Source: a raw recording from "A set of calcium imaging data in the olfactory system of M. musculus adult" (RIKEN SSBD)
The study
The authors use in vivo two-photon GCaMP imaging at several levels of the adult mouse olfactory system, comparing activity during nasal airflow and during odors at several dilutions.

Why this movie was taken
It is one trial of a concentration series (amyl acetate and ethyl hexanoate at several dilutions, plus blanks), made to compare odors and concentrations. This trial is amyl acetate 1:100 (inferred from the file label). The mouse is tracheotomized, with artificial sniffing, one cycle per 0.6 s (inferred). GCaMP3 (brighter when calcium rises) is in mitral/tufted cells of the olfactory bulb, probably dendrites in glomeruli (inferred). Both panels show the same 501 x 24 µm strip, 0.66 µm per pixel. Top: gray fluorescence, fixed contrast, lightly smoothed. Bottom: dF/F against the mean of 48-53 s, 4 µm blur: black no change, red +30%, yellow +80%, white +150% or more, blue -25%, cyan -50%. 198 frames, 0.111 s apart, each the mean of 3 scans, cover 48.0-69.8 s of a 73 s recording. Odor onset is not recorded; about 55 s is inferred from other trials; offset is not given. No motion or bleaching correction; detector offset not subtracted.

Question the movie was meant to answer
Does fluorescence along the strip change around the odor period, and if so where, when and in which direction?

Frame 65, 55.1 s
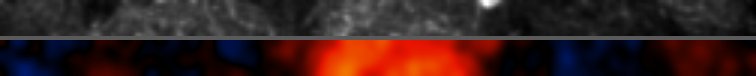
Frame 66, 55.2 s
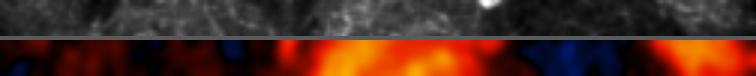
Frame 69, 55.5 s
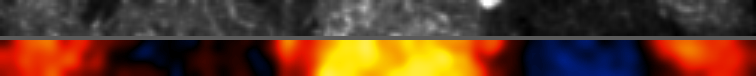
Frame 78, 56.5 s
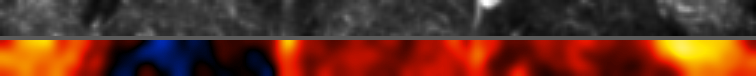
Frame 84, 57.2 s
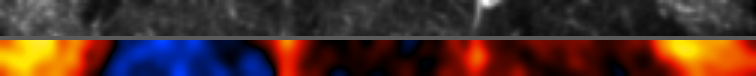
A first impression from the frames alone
Excitation fades during odor, then regrows sniff by sniff to its first peak and persists. Frames and notes: the dendrites reach about 83% at 55.7 s and are near baseline by 57.2 s. They step up from 62.3 s through about 42, 54, 70 and 79% to about 85%, and hold that to 69.8 s. The rise takes 5-6 sniffs and lasts more than 7 s, so a brief off-response fits poorly. The notes say the blank stays flat and a 27-fold more dilute trial shows nearly the same sequence, which argues against an effect of very high concentration alone. Inference: recovery of desensitized sensory neurons meeting residual odor, a rebound in their firing, or release of presynaptic or dendritic inhibition. The same glomerulus may thus signal odor presence weakly and its aftermath strongly.

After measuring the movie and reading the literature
Glomerulus fades during odor, regrows after it ends
In one mouse, in three of four odor trials, a smell-processing unit responded strongly to an odor, faded to near its resting level while its neighbours still responded, and grew active again breath by breath around or after the time the odor appears to have ended.

Each glomerulus gathers axons of sensory neurons sharing one receptor and passes their signal to mitral and tufted cells. In this amyl acetate 1:100 trial the mitral/tufted dendrites of the middle glomerulus brighten to +82%, fall to near baseline by 57.2 s, and climb from 62.1 s over five or six sniffs to about +85%, holding to the end of the excerpt. All 140 of 140 core columns do this.

The sequence repeats in amyl acetate 1:2700 (140/140 columns) and ethyl hexanoate 1:300 (103/140, still rising), but not in ethyl hexanoate 1:2700 (0/140) or the blank (0/140). That is 3 of 4 odor trials in one glomerulus of one mouse. Drift, saturation and texture checks exclude motion and focus, and the averaging and blur used cannot create it.

Odor timing is inferred. Neighbours stay excited through the fade and fall at 61-62 s, and in the blank one region dips from 55 to 62 s, suggesting a valve or flow period. So the fade occurs while odor is probably present, and the regrowth begins about when it ends.

The cause is untested: there is no sensory-axon recording and no odor trace. I lean toward adaptation or partial block of strongly driven sensory neurons with later recovery (about 45%). In ethyl hexanoate the stronger dose fades more and returns at least 3 s later, and there the sniff rhythm nearly vanishes. But several measurements oppose this. Amyl acetate shows no shift over a 27-fold dilution. In both amyl acetate fades the sniff rhythm is larger than at baseline, so input is not silent. The earlier sniff phase I first took as support also occurs in a neighbour that does not fade this way. Ethyl hexanoate 1:2700 dips before its weak rebound. Release of circuit inhibition is therefore a close rival (about 32%). The first reader listed these causes; the data do not choose firmly among them, and the statement that similarity across dilutions opposes a concentration effect holds for one odor only.

Adaptation of glomerular input is known (PMC8059884, PMC4585128). The nearest paper opened, PMC13066794, reports seconds-long OFF activity and rebound in mouse mitral/tufted glomeruli. What remains as possibly new is one glomerulus going from excited to baseline and back to its first level, sniff by sniff. The likely source paper was not readable and may show it. Axon-terminal imaging with a measured odor trace, repeated over doses, would decide.

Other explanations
1. Circuit inhibition during the odor, released afterwards (presynaptic, periglomerular or lateral): about 32%.
   - For: neighbours are active during the fade and fall at 61-62 s, just before the Aa regrowth; input remains sniff-modulated in the Aa fades; the tuft next to it is also suppressed during the Aa odor; PMC13066794 proposes this for mouse OFF responses.
   - Against: Ehx 1:300 stays quiet about 4 s after most neighbours have fallen; PMC8059884 found matching glutamate input and M/T calcium, which does not exclude presynaptic inhibition.

2. Delivered odor itself fades and returns: about 10%.
   - For: no odor trace exists.
   - Against: other glomeruli and the blank's 55-62 s dip indicate one continuous period; return time differs between trials.

3. Pure washout through a best concentration, without adaptation: about 8%.
   - For: later return at the higher Ehx dose.
   - Against: strong first sniffs at full dose; the dip in Ehx 1:2700; no Aa shift.

4. Intrinsic M/T rebound or block in M/T cells: about 4%.
   - Against: plateau of at least 5 s, sniff-locked, over the whole core.

5. Motion, focus, bleaching, averaging or display: about 1%.

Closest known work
Nearest paper opened: PMC13066794 (passages read). Same: mouse M/T glomerular dendrites, activity after offset lasting seconds, rebound excitation, ON-to-OFF transitions mentioned, odor timing checked with a PID. Differs: awake mice, other odors, population vectors with largely mutually exclusive ON and OFF ensembles. Left as new, in the passages read: one glomerulus excited, faded to baseline, then excited again to about the same level, sniff by sniff (2 of 4 odor trials reach the first level; a third is still rising).

Others:
- PMC8059884 (passages read): glutamate input onto M/T dendrites adapts more and loses sniff coherence at higher dose, notably for esters; no recovery after odor in the passages read.
- Lecoq, Tiret and Charpak 2009 (PMC6666444, not open): known only as cited in PMC4585128 and PMC8059884; fast peripheral adaptation at high concentration.
- PMC4585128 (passages read): glomerular habituation after 30 s odor, attributed to the periphery.
- PMC7198493 (passages read): depolarization-induced silencing of receptor neurons, mainly OMP-deficient; mechanism lead only.
- PMC3578271 (passages read): transient OFF responses of juxtaglomerular cells to isoamyl acetate.
- PMC6397952 (passages read): M/T cells tuned to concentration decrements.
- PMC3610170 (passages read): offset signals from sniff bursts in awake mice; unlikely here, as the rhythm is a steady 0.601 s.

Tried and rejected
- Drift, saturation, focus, display scaling: rejected.
- Could processing make it? The 3-scan mean (9 Hz) and 4 um blur cannot create a 5 s fade confined to one glomerulus; normalization is one fixed factor per pixel; the sequence is visible in the raw gray panel. The excerpt does limit it: it ends at 69.8 s, so how long the activity persists and the Ehx 1:300 plateau are unknown.
- Sniff phase advance as a sign of block: rejected as non-specific.
- Loss of sniff modulation as a general feature: rejected, 1 of 3 fading trials.
- General dose dependence: not supported, 1 of 2 odors.
- Different dendrites in the two phases: not supported for Aa (0.89, 0.93); open for Ehx 1:300 (0.67).
- The first reader's argument that the similar dilute trial counts against high concentration: weakened by ethyl hexanoate, not refuted.
- Gray-panel dF/F is about twice the color-panel value, probably from a different black level; only ratios and timing are used across panels.

